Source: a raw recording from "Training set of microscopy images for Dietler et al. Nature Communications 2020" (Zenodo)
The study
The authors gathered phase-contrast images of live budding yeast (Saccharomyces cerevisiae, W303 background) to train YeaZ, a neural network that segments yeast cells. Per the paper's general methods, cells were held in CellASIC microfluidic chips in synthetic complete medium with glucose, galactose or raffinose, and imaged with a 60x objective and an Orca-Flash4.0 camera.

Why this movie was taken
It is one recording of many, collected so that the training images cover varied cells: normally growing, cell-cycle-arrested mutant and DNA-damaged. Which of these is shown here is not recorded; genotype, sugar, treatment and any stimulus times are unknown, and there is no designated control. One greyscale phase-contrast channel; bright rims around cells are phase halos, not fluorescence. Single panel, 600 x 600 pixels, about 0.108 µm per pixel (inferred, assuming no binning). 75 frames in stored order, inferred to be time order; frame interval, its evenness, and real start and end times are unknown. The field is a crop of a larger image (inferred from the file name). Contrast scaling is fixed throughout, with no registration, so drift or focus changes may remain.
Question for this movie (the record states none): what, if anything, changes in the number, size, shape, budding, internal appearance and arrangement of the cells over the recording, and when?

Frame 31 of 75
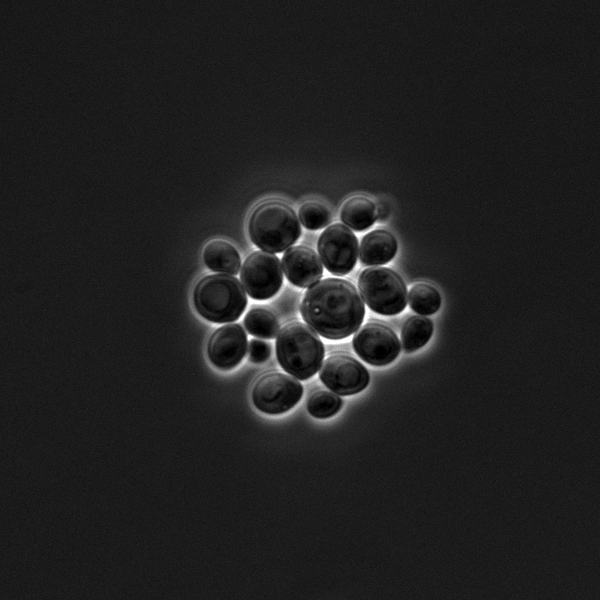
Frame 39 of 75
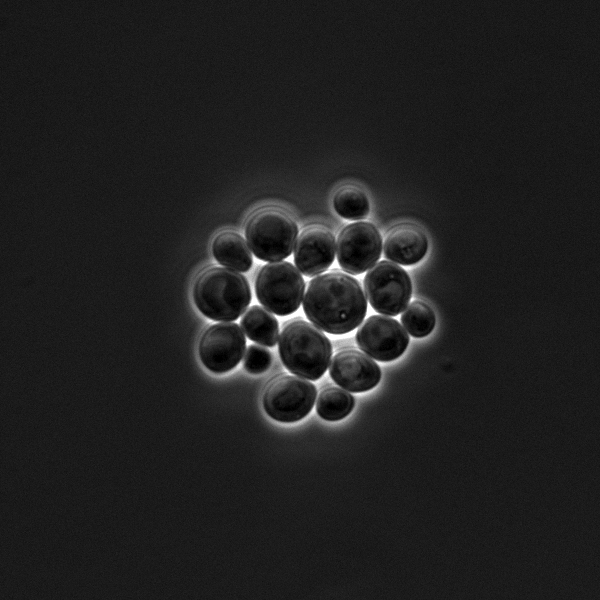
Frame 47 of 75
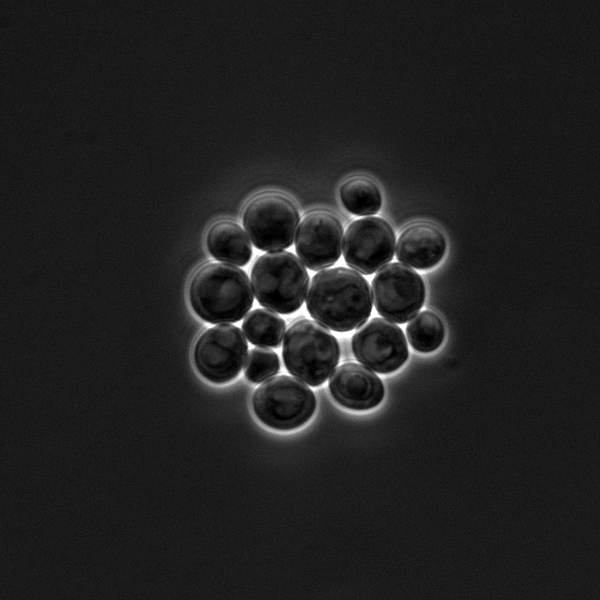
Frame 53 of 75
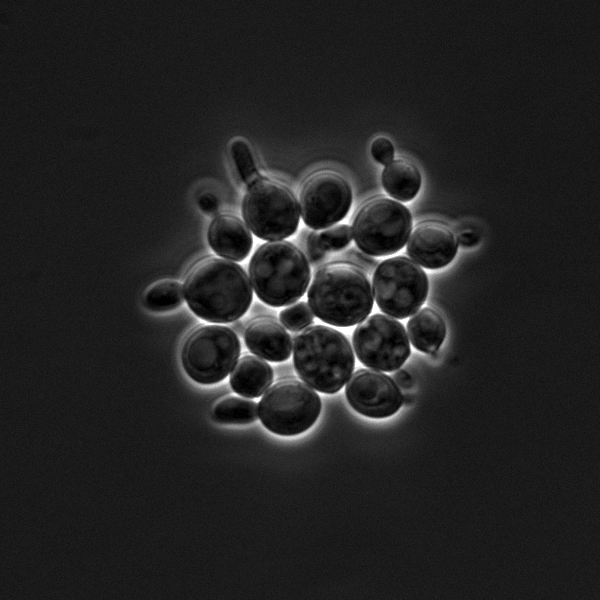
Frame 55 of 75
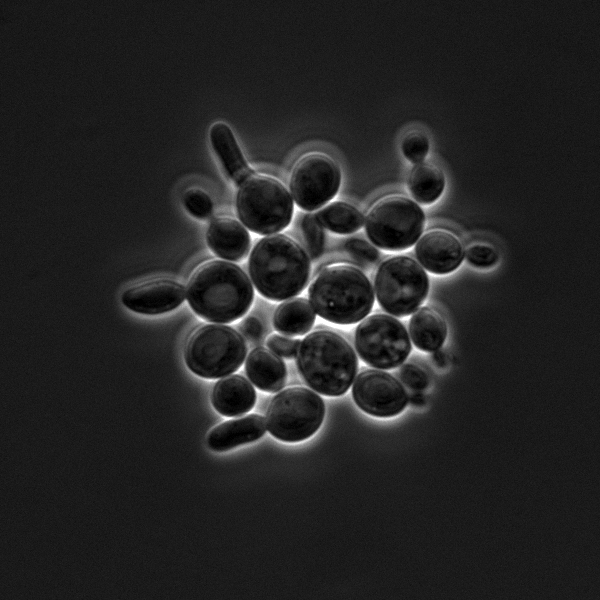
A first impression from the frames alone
A colony-wide budding hold ends with near-synchronous budding that ignores cell size. Seen: budding is staggered until about frame 27. No clear new bud then appears for about 20 frames while large cells swell. From frame 48 to 53 at least nine buds appear, on cells of about 4 to 7 µm, and the first point is on one of the smaller cells. Established: if each cell passed Start by its own size or Whi5 dilution, budding should be staggered, with large cells first. Inference: a shared signal acting before Start was withdrawn and then restored, such as conditional G1 cyclin expression or a nutrient or drug switch. No stimulus is recorded.

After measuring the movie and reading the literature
Yeast colony pauses budding, then buds together
One small yeast colony made no visible new buds for about 20 frames while its cells kept growing, then at least 13 of 18 cells budded within about seven frames, which matches the published behaviour of a laboratory switch for starting cell division.

The size part of the claim is not established. Among 13 of 18 cells with an assigned bud, bud time shows no detectable relation to size (rho 0.29, p 0.33), but 13 cells could reveal only |rho| above about 0.56, and the matching test before frame 27 was not run. Two small central cells showed no bud through frame 62 and no clear one later. Repetition cannot be tested: this is one colony and no other movie was offered.

The hold and release are real. About 14 buds appear by frame 27. I saw none start at 28-47, and 18 of 18 cells are unbudded at 47. About 16 would be expected; the chance of none is near 1e-7, or 4e-4 at half the rate, though early budding is clumped, so this is rough. All 18 cells grew, their summed area rising from 251 to 387 um2 without slowing. Then 13 of 18 cells show a first bud at 48-54, three of these less certain, and at least two further buds have unclear mothers.

Could the data handling have produced it? The frames are a crop in stored order, one focal plane, not averaged. Background and sharpness are smooth, without repeated or spliced frames. A grey patch that might have been a hidden bud fades and leaves no cell. Unknown frame intervals could sharpen the burst but not remove buds during growth. Cells lost from the field slightly lower the counts.

Two further features are seen: rod-like first buds on three mothers, and no clear new bud at 69-75 after another round.

The cause is inferred. A shared switch before Start fits best, probably methionine-controlled CLN2 in cells lacking their own G1 cyclins. The source paper's training set includes pre-Start clnΔ arrested cells, and it uses cln1-3Δ MET3pr-CLN2, whose buds are elongated. Nutrient withdrawal fits less well with unslowed growth, pheromone with the absence of projections, and mitotic arrest or DNA damage with unbudded cells. Genotype and medium log would decide it.

This biology is in print. The nearest paper, PMC2194624, blocked and released this strain in a microfluidic device, with coherent budding of mothers and daughters, larger cells under a long period, and some small daughters missing fast pulses. PMC2797597 describes the same block, and PMC4016136 says pulses force budding regardless of size. Nothing beyond this colony's own time course is left as new.

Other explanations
1) Nutrient or sugar withdrawal and return, about 9%. For: shared pre-Start hold. Against: growth continued without slowing. Not testable without the medium log.
2) Mating pheromone added and removed, about 3%. Against: no projections at 28-47.
3) DNA damage, cdc20 or clb1-6 arrest, about 2%. Against: established knowledge says budded or filamentous arrest, but 18 of 18 cells are unbudded at 47.
4) Hidden buds or uneven frame intervals, about 3%. Single focal plane and unknown intervals leave this open. Against: smooth focus, no concealed bud emerges grown, the one grey patch fades; a changed interval cannot delete buds while growth goes on.
5) Chance or inherited synchrony in a related colony, about 3%. For: no new buds at 5-12 and clumps at 14-27. Against: zero where about 16 expected, in a gap more than twice as long.

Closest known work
Nearest: PMC2194624 (opened): cln1,2,3 MET3pr-CLN2 cells blocked with methionine and pulsed without it in a microfluidic device; the microcolony buds coherently, mother-daughter asymmetry is abolished, cells get larger with a long period, and with a faster period some small daughters miss a pulse. Same: colony hold, growth, near-synchronous budding over a range of sizes. Differs: known genotype and medium, reporters, 20 min pulses. Left as new: nothing beyond one more unlabelled example.
PMC2797597 (opened): same strain, W303, blocked pre-Start in methionine, released by a 20 min pulse; differs by Whi5 and SBF readout.
PMC4016136 (opened): model; pulses force budding regardless of size; simulation, cln3 background.
PMC13721752 (opened): optogenetic Cln2 arrest and release; Cln2 overexpression elongates cells; light control.
PMC8177710 (opened): cells without MET3pr-Cln2 stay in G1 or fail to bud; cyclin-replacement strains.
PMC2672520 (Charvin 2009): could not be opened; known through PMC4016136.
PMC7665014 (opened): source paper.

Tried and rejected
Threshold and watershed segmentation caught halo; seeded gradient watershed leaked along vacuoles; both discarded. Polar contour clips the halo side of edge cells A, B, E, F, K, so their areas are low; size test repeated with 10-40% enlargement. Bud times are by eye, one scorer. Pre-27 size-order test not run. Hidden-bud check found none.

